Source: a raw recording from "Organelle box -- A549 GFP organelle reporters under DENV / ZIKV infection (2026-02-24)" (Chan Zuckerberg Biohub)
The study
Live human lung adenocarcinoma cells (A549), each well carrying one of six GFP-tagged organelle markers, were imaged in 3D every 6 h on a spinning-disk confocal in two uninfected replicate wells, a Dengue-virus well and a Zika-virus well. The collection allows organelles to be compared over time with and without infection.

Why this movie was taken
It is one field of an uninfected control well (A6) with GFP-tagged PEX3, a peroxisome marker. Left panel: GFP, the archive's maximum projection, which may not span the cells' whole depth; shown reduced in size with gamma 0.7 and fixed contrast, so the brightest parts can saturate. Right panel: label-free phase of the same field, one plane, reconstructed from brightfield. There are 4 frames, at 0, 6, 12 and 18 h after the first; scale 0.352 µm per pixel. No virus was added to this well. Cells can move, divide or detach unseen between frames, and no correction for bleaching, drift or focus was added. Fields of one well may overlap. The field was not chosen for what it shows and may be uneventful.

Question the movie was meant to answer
Without infection, what do the PEX3 signal and the cells look like over 18 h, and does either change?

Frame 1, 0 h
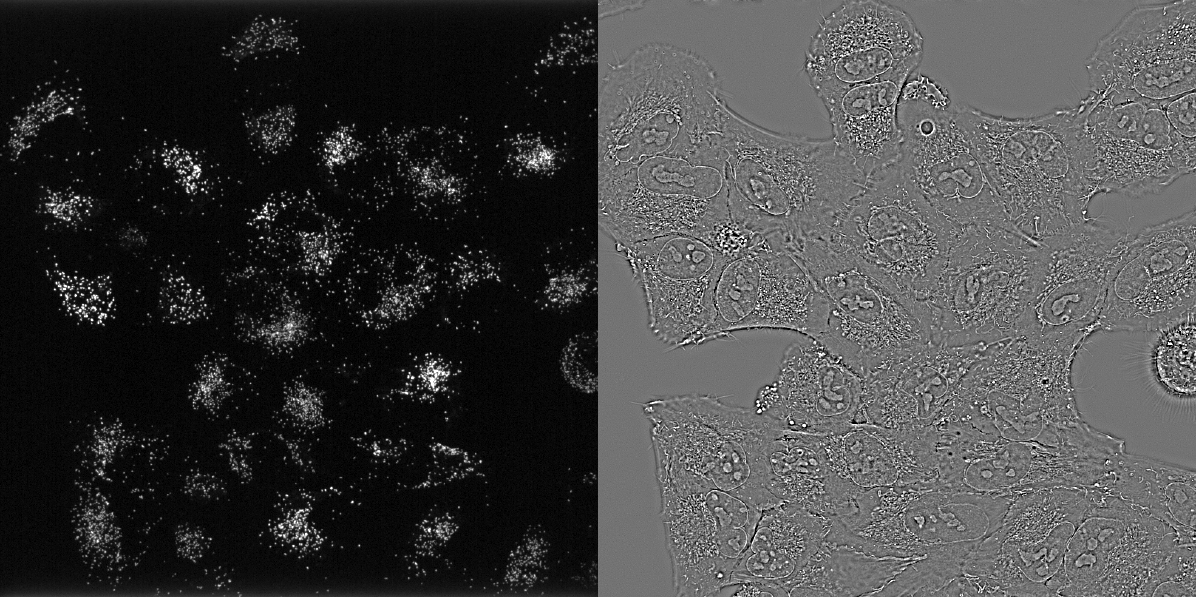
These A549 cells, from a human lung adenocarcinoma, carry peroxisomes marked by PEX3-GFP. PEX3 sits in the peroxisomal membrane and docks PEX19, the chaperone that delivers newly made membrane proteins. Peroxisomes shorten very-long-chain fatty acids, help make ether lipids and handle hydrogen peroxide; they grow and divide, and old ones are removed by autophagy. In other work they also carry the antiviral adaptor MAVS, and infection with dengue, West Nile or Zika virus lowers their number; dengue and Zika capsid proteins bind PEX19, although Zika capsid reduces peroxisomes even when that binding is disrupted (PMC8874546). This well therefore sets the baseline: how much peroxisomes vary without virus.

At the start, most cells look healthy, forming a well-spread but incomplete sheet with free edges, flat nuclei and prominent nucleoli. PEX3 marks many separate puncta with little diffuse signal, as expected if most of it is in peroxisomal membranes. Many cells gather them beside the nucleus, others scatter them widely; microtubule-based transport probably sets this arrangement. Signal also varies between cells, through PEX3 level, peroxisome number or cell thickness. One rounded cell at the field's edge, with PEX3 signal around its rim, may be in mitosis or detaching. Small granular bodies among the spread cells are probably dying cells or their remains, so some loss occurs without infection.

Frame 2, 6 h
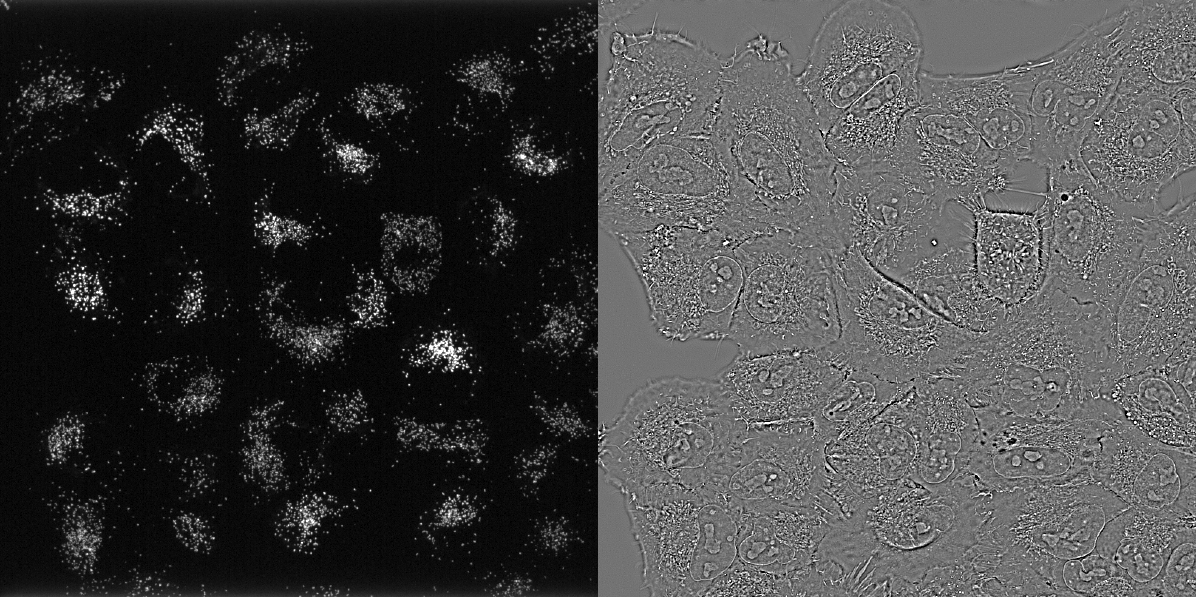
The uninfected sheet is closing its gaps: bare substrate falls from about 20% to 8% of the field as cells fill one side notch and spread a broad, thin lamella into the opposite one. Migration and spreading account for much of this, and division probably adds cells.

One cell inside the sheet has drawn in to a compact, boxy body with sharp edges and thin strands to its surroundings. Its nuclear outline and nucleoli are no longer clear, and short rods radiate from its middle, as condensed chromosomes would. Its PEX3 puncta are sparse in a central dark zone about 10 µm across and denser on two opposite sides of it. This fits a cell near metaphase with peroxisomes kept off the chromosomes, perhaps gathered toward the poles as in HEK293 and HeLa cells (PMC2633614), though no DNA or spindle marker confirms it. The earlier rounded cell is gone and flat cells occupy its place; it may have divided and respread, or detached.

Elsewhere, peroxisomes remain discrete, often in crescents beside the nucleus, with no clear sheet-wide loss or diffuse PEX3. About a dozen cells can be followed by their nuclei, and most keep their peroxisome cluster on much the same side of the nucleus, so this polarity can outlast 6 h of migration.

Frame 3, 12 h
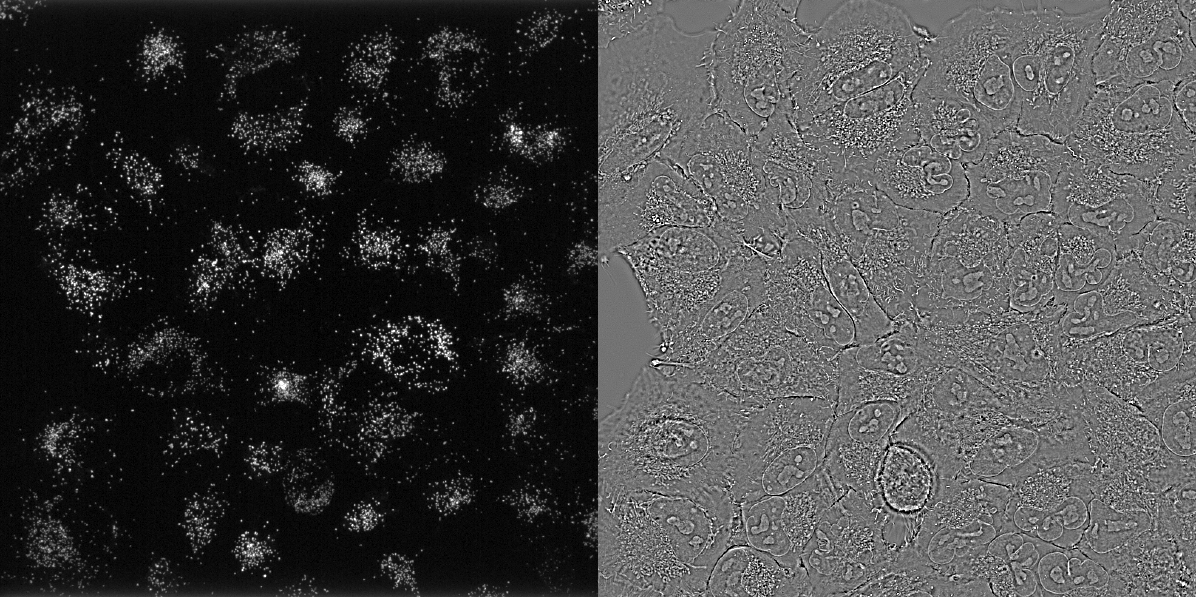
The uninfected cells have nearly closed the sheet, leaving small gaps at its edges, about 3% of the field, and are probably still proliferating. Where the boxy cell stood, several small flat neighbours now lie side by side with separate PEX3 clusters, one much fainter. This favours the mitosis reading over lasting stress, although the division fell between frames and which two are the daughters is unclear. Several other neighbouring pairs have small or lobed nuclei with large, irregular nucleoli, as expected of recent daughters. Another cell has rounded up on thin retraction fibres, its PEX3 fine and dim and about three times stronger in one half than the other. It is probably entering or in mitosis, but its chromosomes cannot be made out.

The brightest cell at 0 and 6 h had its peroxisomes capped beside the nucleus. What is probably the same cell, with a similar small inclusion at its nuclear edge, now spreads equally coarse puncta in a ring around it, so peroxisomes can be rearranged within 6 h without virus, presumably along microtubules. A smaller cell instead packs them into a tight focus, perhaps near its centrosome.

PEX3 remains punctate, with no clear sheet-wide loss. The smaller clusters fit more crowded, recently divided cells.

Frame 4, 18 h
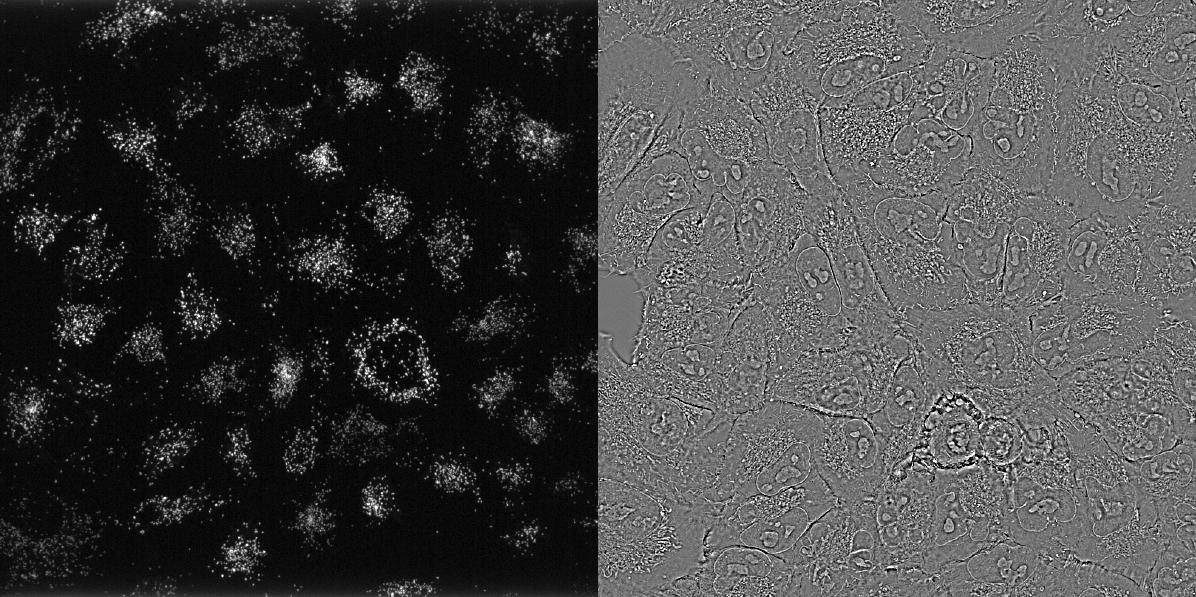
The uninfected sheet is now almost confluent: cells have closed the upper gaps and narrowed the side notch to a small bay, under 1% of the field. Where cells crowd together, many keep compact PEX3 clusters, while large flat cells spread theirs thinly.

The rounded cell is gone, and nearby sit two small, touching, sharp-edged cells with reformed nuclei and dim, fine PEX3. Together they carry about as much signal as that cell did, so they are probably its daughters, still respreading after an unseen division. The larger holds most of it, roughly five to one; inheritance may have been unequal, or the projection misses part of the smaller cell. The larger one's rough, blistered edge leaves stress or death possible.

The ring arrangement has persisted and become clearer: peroxisomes encircle that cell's flat, intact nucleus, with few puncta over it. It is therefore an interphase layout, not mitotic dispersal. The tight focus has probably loosened into an elongated cluster.

Over 18 h, then, peroxisomes change arrangement as cells move and divide, yet PEX3 remains punctate. Visible nuclei rise from about 32 to 55 and detectable puncta from about 2,500 to 3,500, so the population grows with the cells, though perhaps not fully in step. Typical puncta dim by about 15%; bleaching, dilution by division and crowding are not separated.

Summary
Uninfected A549 cells keep a discrete peroxisome population while they spread, migrate and probably divide. PEX3-GFP marks the peroxisomal membrane, where PEX3 docks PEX19 for membrane-protein delivery. Transport along microtubules probably positions the organelles, while growth, fission and autophagy set their number; none of these processes is resolved here.

At 0 h the cells form an incomplete sheet, with peroxisomes clustered beside nuclei or scattered. By 6 h the cells are filling the gaps, most cells that can be followed keep their cluster on the same side of the nucleus, and one compact cell, probably near metaphase, has peroxisomes on either side of a dark centre with rod-like bodies. By 12 h small flat neighbours occupy its place, another cell has rounded up with fine, dim, one-sided PEX3, and one bright cell carries a coarse peroxisome ring around its nucleus. By 18 h the sheet is almost confluent, the ring persists, and two small, dim cells near the rounded cell's former place are probably its daughters. Divisions fell between frames, so mitosis is inferred.

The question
This movie answers the question partly. Both cells and PEX3 change without infection: bare substrate falls from about 20% to under 1% of the field and visible nuclei rise from about 32 to 55, by division, migration or both. Peroxisomes take up perinuclear caps, scatter, tight foci and a ring (0, 6, 12 and 18 h). PEX3 stays punctate in all four frames, with no shift to diffuse signal. Most cells look healthy, although a few granular bodies at 0 h suggest some loss.

Detectable puncta rise from about 2,500 to 3,500, less than the nuclei do, and typical puncta dim by about 15%. Two of three other uninfected fields dim similarly and one does not. A modest fall per cell is therefore possible but not settled: crowding hides puncta, and bleaching and dilution are not separated. That needs counting per cell through the full depth, with a bleaching control. One field cannot represent the well.

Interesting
1. One cell keeps peroxisomes ringed around its flat nucleus at 12 and 18 h, probably after a one-sided cap at 0 and 6 h. Its microtubules may have reorganised around the nucleus. The ring is clear; the cell's earlier identity is less certain, though a similar inclusion at the nuclear edge at 6 and 12 h supports it. Imaging every few minutes with tubulin and centrosome markers, then adding nocodazole, would test this.

2. Two touching nuclei in the upper sheet have PEX3 clusters on their outer, opposite sides in all four frames. A border running on past the nuclei at 12 and 18 h favours two abutting cells, perhaps sisters with mirrored polarity, over one binucleate cell. The pattern is clear, its cause unknown. Membrane and centrosome labels, with lineage tracking, would test this.

3. The rounded cell at 12 h and its probable daughters at 18 h have dim, fine PEX3, and the larger daughter shows about five times the signal of the smaller. Together they match the rounded cell, so inheritance may have been unequal without loss; stress or a projection that misses part of a tall cell could also explain it. In the second uninfected well, touching pairs that look newly divided are also mostly dim. Confidence is low. Full-depth tracking with DNA and death markers would test this.

